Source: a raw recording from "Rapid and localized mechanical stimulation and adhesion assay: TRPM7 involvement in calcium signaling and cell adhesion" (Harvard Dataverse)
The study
The authors vibrate a soft gel beside human umbilical vein endothelial cells (HUVECs) with a glass probe and measure intracellular calcium. One series varies the gel coating; the other compares siRNA against TRPM7, an ion channel that also has a kinase domain, with non-targeting siRNA.

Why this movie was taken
It is one of many single-field recordings made to compare the siRNA conditions, and was not chosen for what it shows. The cell received TRPM7 siRNA 2 days earlier (from the file name) and sits on fibronectin-coated polyacrylamide (about 20 kPa) at 37 °C. Left: DIC. Right: same field, YPet/ECFP ratio of the Cameleon sensor (higher = more calcium); log scale, blue ≤1.5, cyan 2.0, green 2.7, yellow 3.7, red ≥5. Brightness follows sensor fluorescence; colour in dim areas is unreliable. 40x widefield, about 0.4 µm per pixel (inferred). 20 unevenly spaced frames: 30 s apart from 0 to 120 s, then 237 and 242 s, every 10 s to 352 s, then 382 and 412 s. The stimulus (about 207 Hz) fell in the gap between frames 5 and 6; it was not filmed, and the probe's position is not logged. Fluorescence was smoothed and background-subtracted, without bleach or drift correction.

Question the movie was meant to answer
Does the calcium ratio in this cell differ before and after the vibration, and if so, when and where?

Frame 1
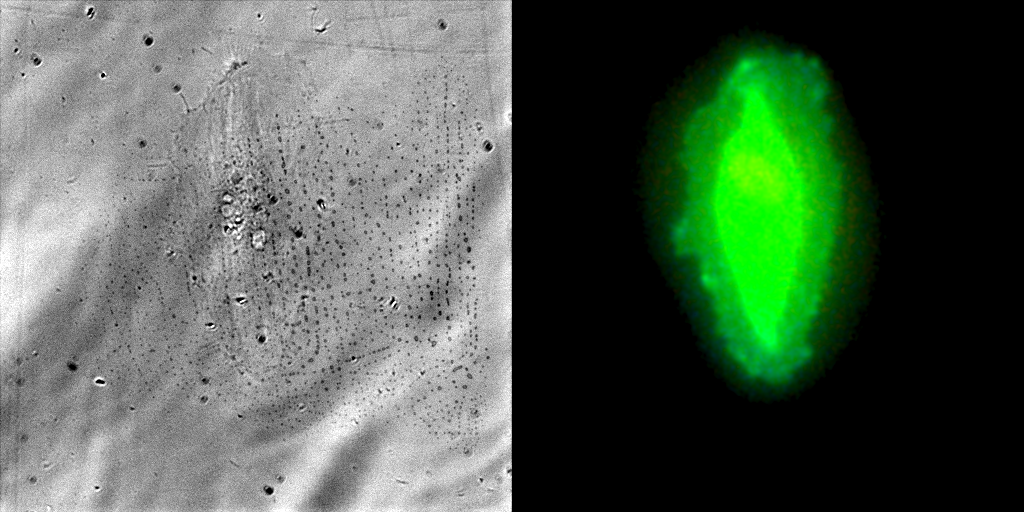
This is a single human endothelial cell, gripping the fibronectin-coated gel through integrins that connect to its actin cytoskeleton. Endothelial cells normally keep cytosolic calcium very low by pumping it out across the plasma membrane and into the ER. Force on their adhesions can admit calcium through membrane channels or release it from the ER. TRPM7 is one candidate: it passes calcium and magnesium and carries a kinase domain. The siRNA should have lowered its level, but the movie cannot show by how much. The coming vibration asks whether this cell still converts substrate motion into a calcium signal. Cameleon reports the answer: calcium-bound calmodulin folds onto its partner peptide, increasing energy transfer from ECFP to YPet.

The cell now looks well spread and polarised, with fine lengthwise striations in DIC, probably stress fibres, and vesicles clustered in its thick middle, presumably beside the nucleus. The ratio is fairly even, near 2.8 through the spindle-shaped body and somewhat lower, near 2.7, in the thin margins. A slightly higher patch, close to 3, lies near the vesicles; it could be a real perinuclear difference or reflect how the sensor behaves in or over the nucleus. This looks like a resting level, though one frame cannot show that it is steady.

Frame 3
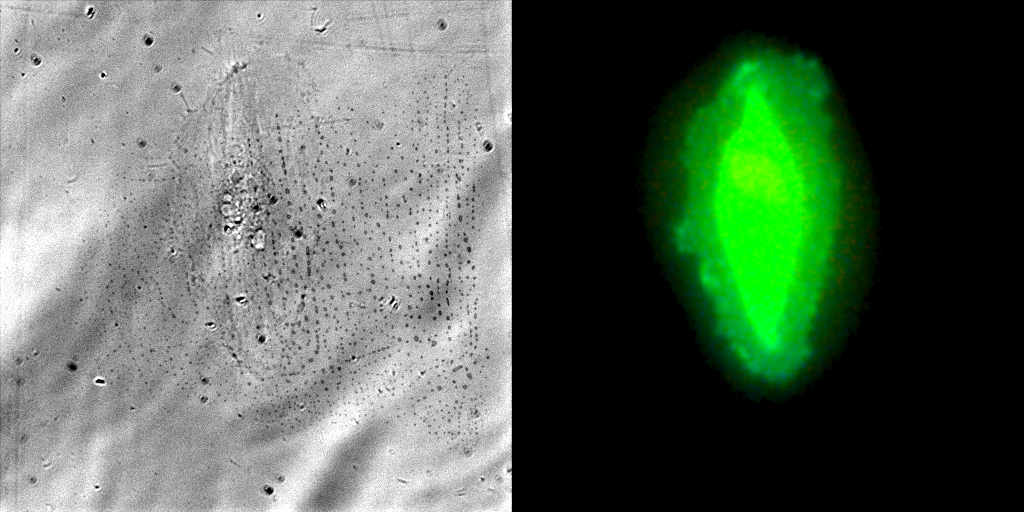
The cell holds its calcium nearly steady before the stimulus while one end begins to pull in. Over these three frames, which the recording schedule places at 0, 30 and 60 s, the ratio stays near 2.8 through the spindle-shaped body and lower in the margins, changing by less than 1%, with no spike, oscillation or travelling wave. This implies that calcium entry and leak are closely matched by extrusion and ER uptake, though a brief transient could fall unseen between frames 30 s apart. TRPM7 siRNA has therefore not left the cell visibly unstable at rest, though any effect on its resting level cannot be judged without a control cell.

The slightly higher patch near the vesicles persists in the same place, so it is a standing regional difference rather than a passing calcium release. Its cause remains open. Meanwhile the cell tip nearer this patch withdraws by about 1 µm, and a small lobe of the side margin shrinks slightly. Actin flow and local loosening of adhesions probably drive both, without any clear ratio change and before any vibration. The lengthwise striations stay in place.

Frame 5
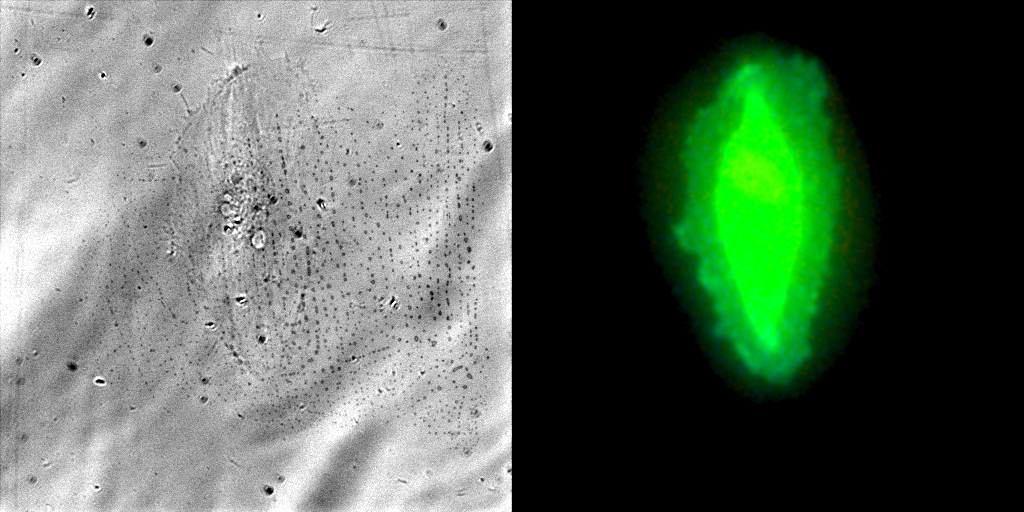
The cell shows no calcium signal in its last look before the vibration, but its ratio is drifting down and its edge is still withdrawing. By the recording schedule these frames fall at 60, 90 and 120 s. The ratio slips by about 1% and does so throughout, in the spindle-shaped body, the perinuclear patch and the margins alike, with no spike or wave. A small fall in calcium would do this. So would YPet bleaching, since yellow acceptor proteins are prone to photobleaching and also sensitive to pH (PMC5607329).

The higher perinuclear patch stays in place, which again argues against a passing release from the ER. The tip nearer the patch pulls back a further 0.8 µm or so, close to 1 µm per minute since the start, and the side lobe narrows, its near-body flank drawing in by about 2 µm. This looks like slow actomyosin-driven retraction, already under way without the stimulus. The baseline is therefore drifting faintly downward, so a later rise would run against that drift, whereas a small later fall would be hard to credit to the stimulus.

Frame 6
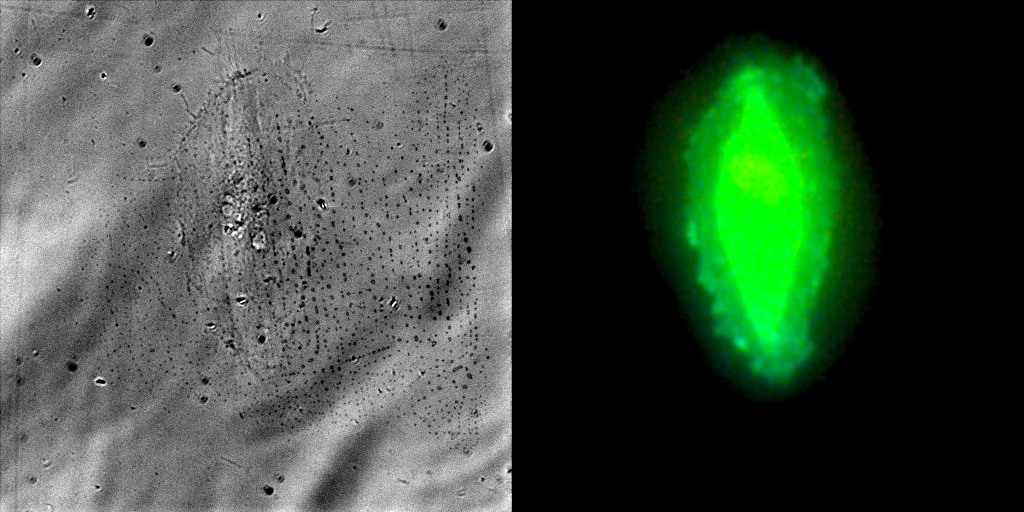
The cell comes through the vibration with no visible calcium rise. By the recording schedule this frame falls at 237 s, the first after the unfilmed stimulus and 117 s after the previous one. The spindle-shaped body reads about 1% lower than before, as its earlier drift predicts, the perinuclear patch remains only slightly higher, and no part of the margin shows a convincing local rise. Imaging is said to have resumed at once after the probe was lifted, and in other recordings of this series, control and TRPM7 siRNA alike, responding cells were still clearly raised in the first frame back. A response of that kind should therefore have been caught; one that was very brief, or already over, could still be missed. A weak response would fit reduced TRPM7, but one cell cannot show that.

The main change is at the edge. The side lobe has drawn in by about 3 µm, leaving a compact, sensor-bright fold, with smaller bright spots along the margin toward the far end. The tip nearer the patch has retreated about 2 µm, at the same 1 µm per minute as before, and fine threads now show beyond it, probably retraction fibres. The retraction neither began nor visibly sped up with the vibration. The slightly lower ratio in these folds is no evidence of local calcium entry, and the cell remains attached.

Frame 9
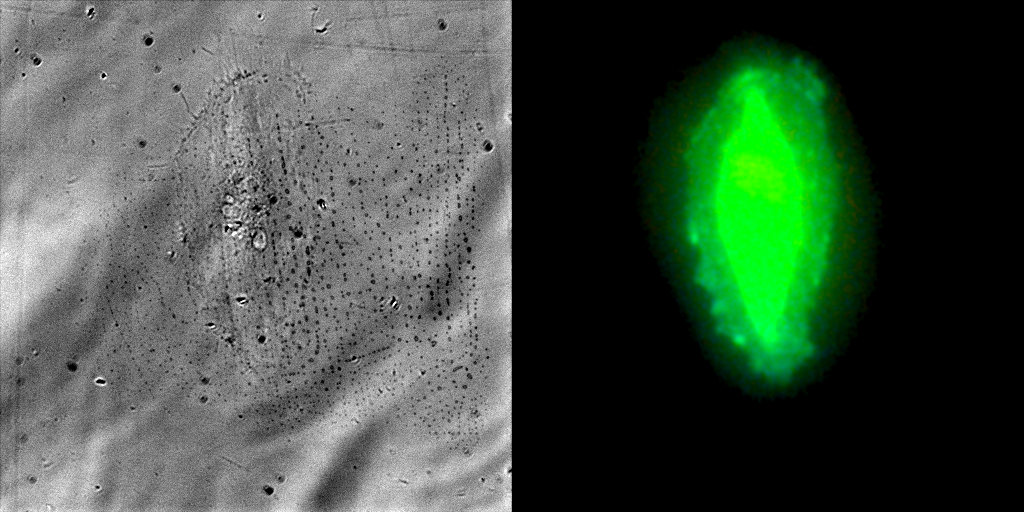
The cell shows no delayed calcium rise after the vibration and no clear falling tail of an earlier one. By the recording schedule these frames run from 237 to 262 s, closely enough spaced to show a recovery. The ratio declines by about 1% in body and margins together, with the perinuclear patch still only slightly higher and no spreading wave. That is far smaller than the recoveries seen in responding cells of this series, where the fall back toward rest takes tens of seconds to minutes. It continues the earlier drift, perhaps a little faster because the sensor is now exposed more often. Either the cell did not respond, or its response was small or already finished by 237 s; the movie cannot assign either to TRPM7 loss.

The bright fold at the side margin becomes more compact and brighter, so membrane and cytoplasm are probably being gathered as the edge pulls in. The neighbouring ratio does not rise with it. The tip nearer the patch retreats a little further, by somewhat under 1 µm, behind a scalloped rim with fine threads beyond. The retraction thus goes on without a detectable calcium signal, and the lengthwise striations remain intact.

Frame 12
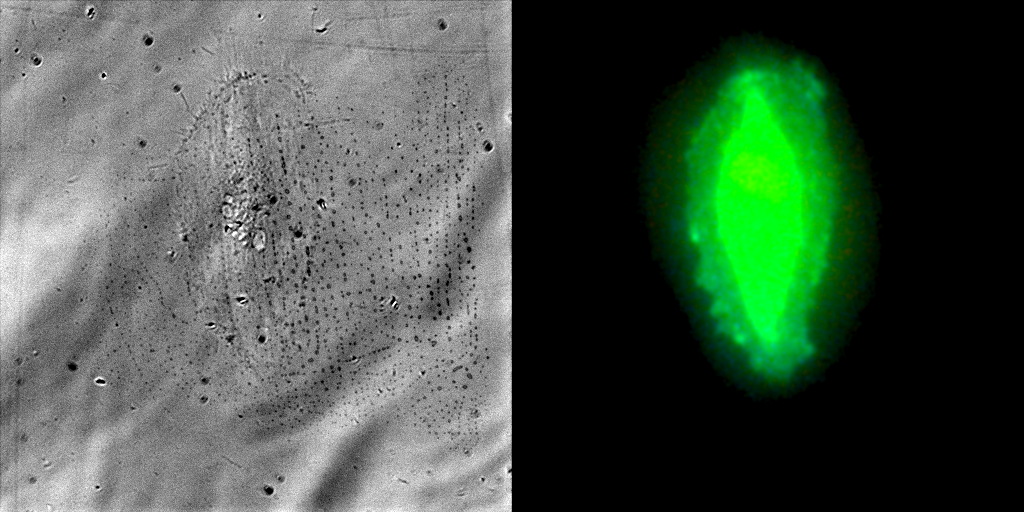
The cell develops no late calcium response. By the recording schedule these frames run from 262 to 292 s, 10 s apart. The ratio slips by about half a percent through the body, continuing the slow drift, with no rise anywhere. Together with the preceding frames, this gives nearly a minute without a calcium signal after the vibration, which argues against a slow store-release wave or continuing oscillations of the kind agonists can trigger in other endothelial cells. It still does not exclude a very brief rise before filming resumed, or show what TRPM7 contributes.

The slightly higher patch keeps its place and its oval, roughly nucleus-sized outline just beside the vesicles. That favours sensor in or over the nucleus as its source, though no nuclear marker confirms this. The fold at the side margin goes on condensing into a small bright spot, and the nearby tip creeps inward by less than half a micrometre. Retraction is therefore slow but not finished, while the cell remains spread and anchored.

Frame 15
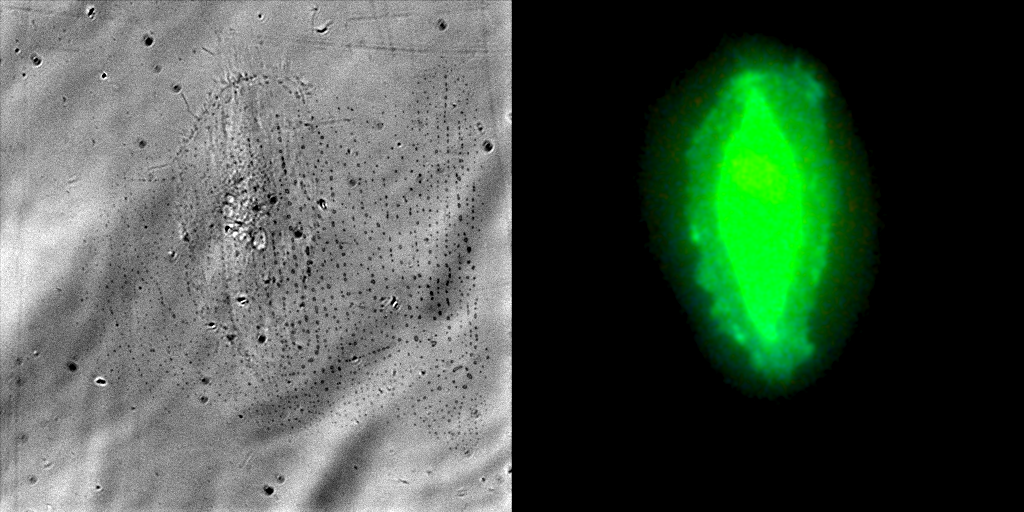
The cell shows no calcium response, and even the slow drift nearly pauses. By the recording schedule these frames run from 292 to 322 s, so 85 s have now passed since filming resumed without a rise. The ratio in the spindle-shaped body and the slightly higher perinuclear patch varies by no more than flicker.

This lack of change bears on the ER. In other endothelial cells, emptying the stores opens store-operated entry through STIM1 and Orai1 (PMC5316956), which can hold calcium above rest for minutes. No such plateau appears here, so a large, lasting store depletion during the unfilmed gap is less likely, though a brief, quickly cleared transient remains possible. The part TRPM7 plays is still untestable in one cell.

The small fold at the side margin shrinks slightly and the retracting tip hardly moves, so edge activity is also quiet, with no accompanying ratio change. The striations remain in place, and adhesion shows no sudden delayed failure.

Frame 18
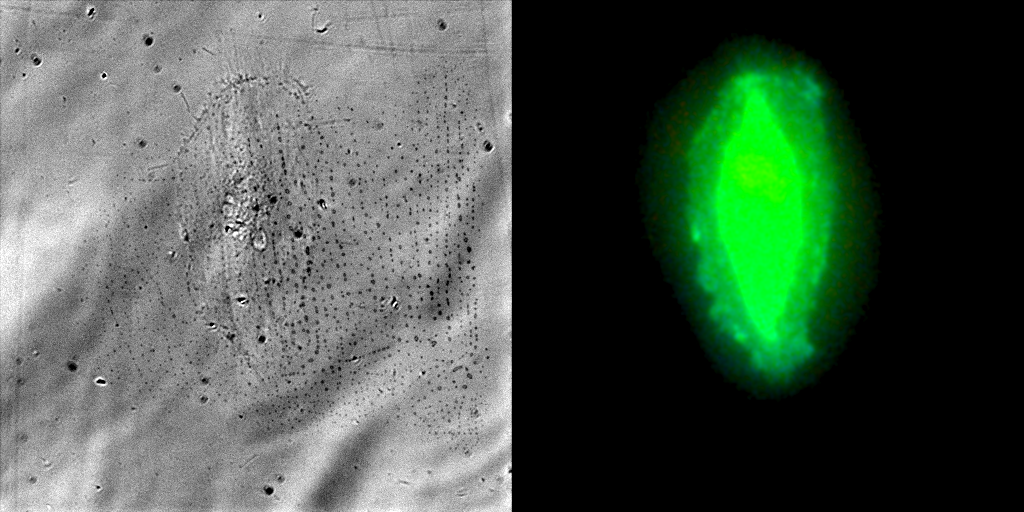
The cell still shows no calcium response. By the recording schedule these frames run from 322 to 352 s, 115 s since filming resumed. The spindle-shaped body, margins and perinuclear patch all slip together by about another 1%, without a spike or wave, and the patch stands out from the body as much as before. A fall this even is unlike a local response. Slow YPet bleaching, a small change in pH or a gentle fall in resting calcium could each produce it, so it should not be read as a late effect of the vibration.

The tip nearer the patch resumes its retreat, by somewhat under 1 µm, and small bright folds persist along the margins. Actomyosin pulling against loosening adhesions probably continues here. No local ratio rise accompanies it, which again suggests that this edge activity needs no calcium signal large enough for the sensor to show. The striations persist and the cell remains anchored.

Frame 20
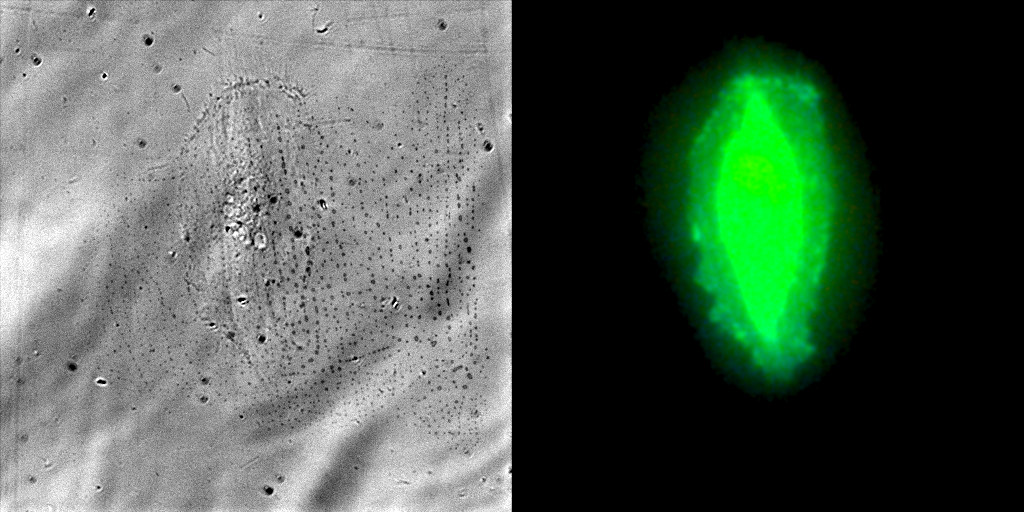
The cell ends the recording without a calcium rise, but with its edge retracting faster. By the recording schedule these frames fall at 352, 382 and 412 s, so no rise appears in any frame over the 175 s since filming resumed, though a brief transient could again slip between frames 30 s apart. The body slips by about another 1%, ending near 2.6 to 2.7. The perinuclear patch holds its place and loses slightly more, too little to separate a calcium fall from bleaching.

The tip nearer the patch withdraws by about 1.6 µm in this last minute, its quickest stretch, and its outline flattens into a scalloped rim with fine threads beyond, probably retraction fibres held by remaining adhesions. No local ratio rise accompanies this.

For the movie's question, the cell shows no calcium rise after vibration, in the body or at the margins; the only difference is a slow, cell-wide decline that began before it. Whether it responded very briefly before filming resumed, and whether TRPM7 loss prevented a response, remains unknown without filming through the stimulus and comparing many control cells.

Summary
This endothelial cell grips its fibronectin-coated gel through integrins linked to actin. It keeps cytosolic calcium low by balancing entry and leak against extrusion and ER uptake. Substrate motion could disturb that balance through membrane channels, possibly including TRPM7, or through ER release, and Cameleon would report a rise as a higher ratio. All times here follow the recording schedule.

From 0 to 120 s the spindle-shaped body slipped from about 2.81 to 2.77, with lower ratios in the margins and a slightly higher perinuclear patch. The vibration fell in the unfilmed gap. From 237 to 412 s the ratio slipped on from about 2.74 to 2.64, with no spike, wave or plateau. The whole decline, 5–6%, was nearly uniform across the cell and made no clear step at the stimulus.

The cell was meanwhile retracting. The tip nearer the patch withdrew about 7 to 8 µm in all, at 1 µm per minute before, across and after the vibration, and faster in the last minute. The opposite end drew in by about 3 µm, and the side lobe condensed into a small bright fold, mostly between 120 and 237 s. The sensor-bright footprint shrank by roughly a tenth, but the cell stayed attached.

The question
The movie answers this partly. It shows no calcium rise after vibration: frame 6 (237 s) lies within about 0.5% of the trend set by frames 1–5, and no part of the margin shows a convincing local change. The ratio is lower afterwards, but that decline began before the stimulus. Bleaching or pH could cause it. A same-day TRPM7 siRNA cell showed no such drift, so bleaching common to all recordings does not fully explain it, and a slow fall in resting calcium remains possible.

The movie cannot exclude a very brief or weak rise, because 117 s are missing. A response like those in other recordings should have been caught, however: two non-targeting and two TRPM7 siRNA cells were clearly raised in the first frame after the stimulus, one for less than about 30 s and others for a minute or more. Since some TRPM7 siRNA cells respond, and the only other flat cell examined came from the same day, this result cannot be linked to TRPM7 without knockdown measurement and same-day controls.

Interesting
1. The tip nearer the patch withdraws from 0 to 412 s, forming a scalloped arc with fine threads beyond it. Migrating cells leave long, thin retraction fibres in this way (PMC9786993). I am confident of the withdrawal and its steady pace, less so of the fibres. It started before vibration; imaging actin and paxillin in unstimulated and control-siRNA cells would test its cause.

2. The perinuclear patch keeps a higher ratio throughout, with an oval, roughly nucleus-sized outline beside the vesicles. It could reflect sensor behaviour in or over the nucleus, or truly higher calcium. The same-day TRPM7 siRNA cell has comparable central patches; the two non-targeting cells do not obviously show them. I am confident that it persists but not of its cause. A nuclear dye, confocal imaging, in-cell calibration and a calcium-insensitive Cameleon would help.

3. The slow, cell-wide ratio decline is measurable only by following the same area through all frames. If it were real calcium, the cell began above its settled level and was relaxing as it retracted. Confidence in the decline is high, in its meaning low; following ECFP and YPet separately, with unstimulated cells at the same exposure, would distinguish bleaching from calcium. The rows of dark dots in DIC are not cell structures: the same pattern recurs in the same place in other dishes and on other days, so it belongs to the imaging system.

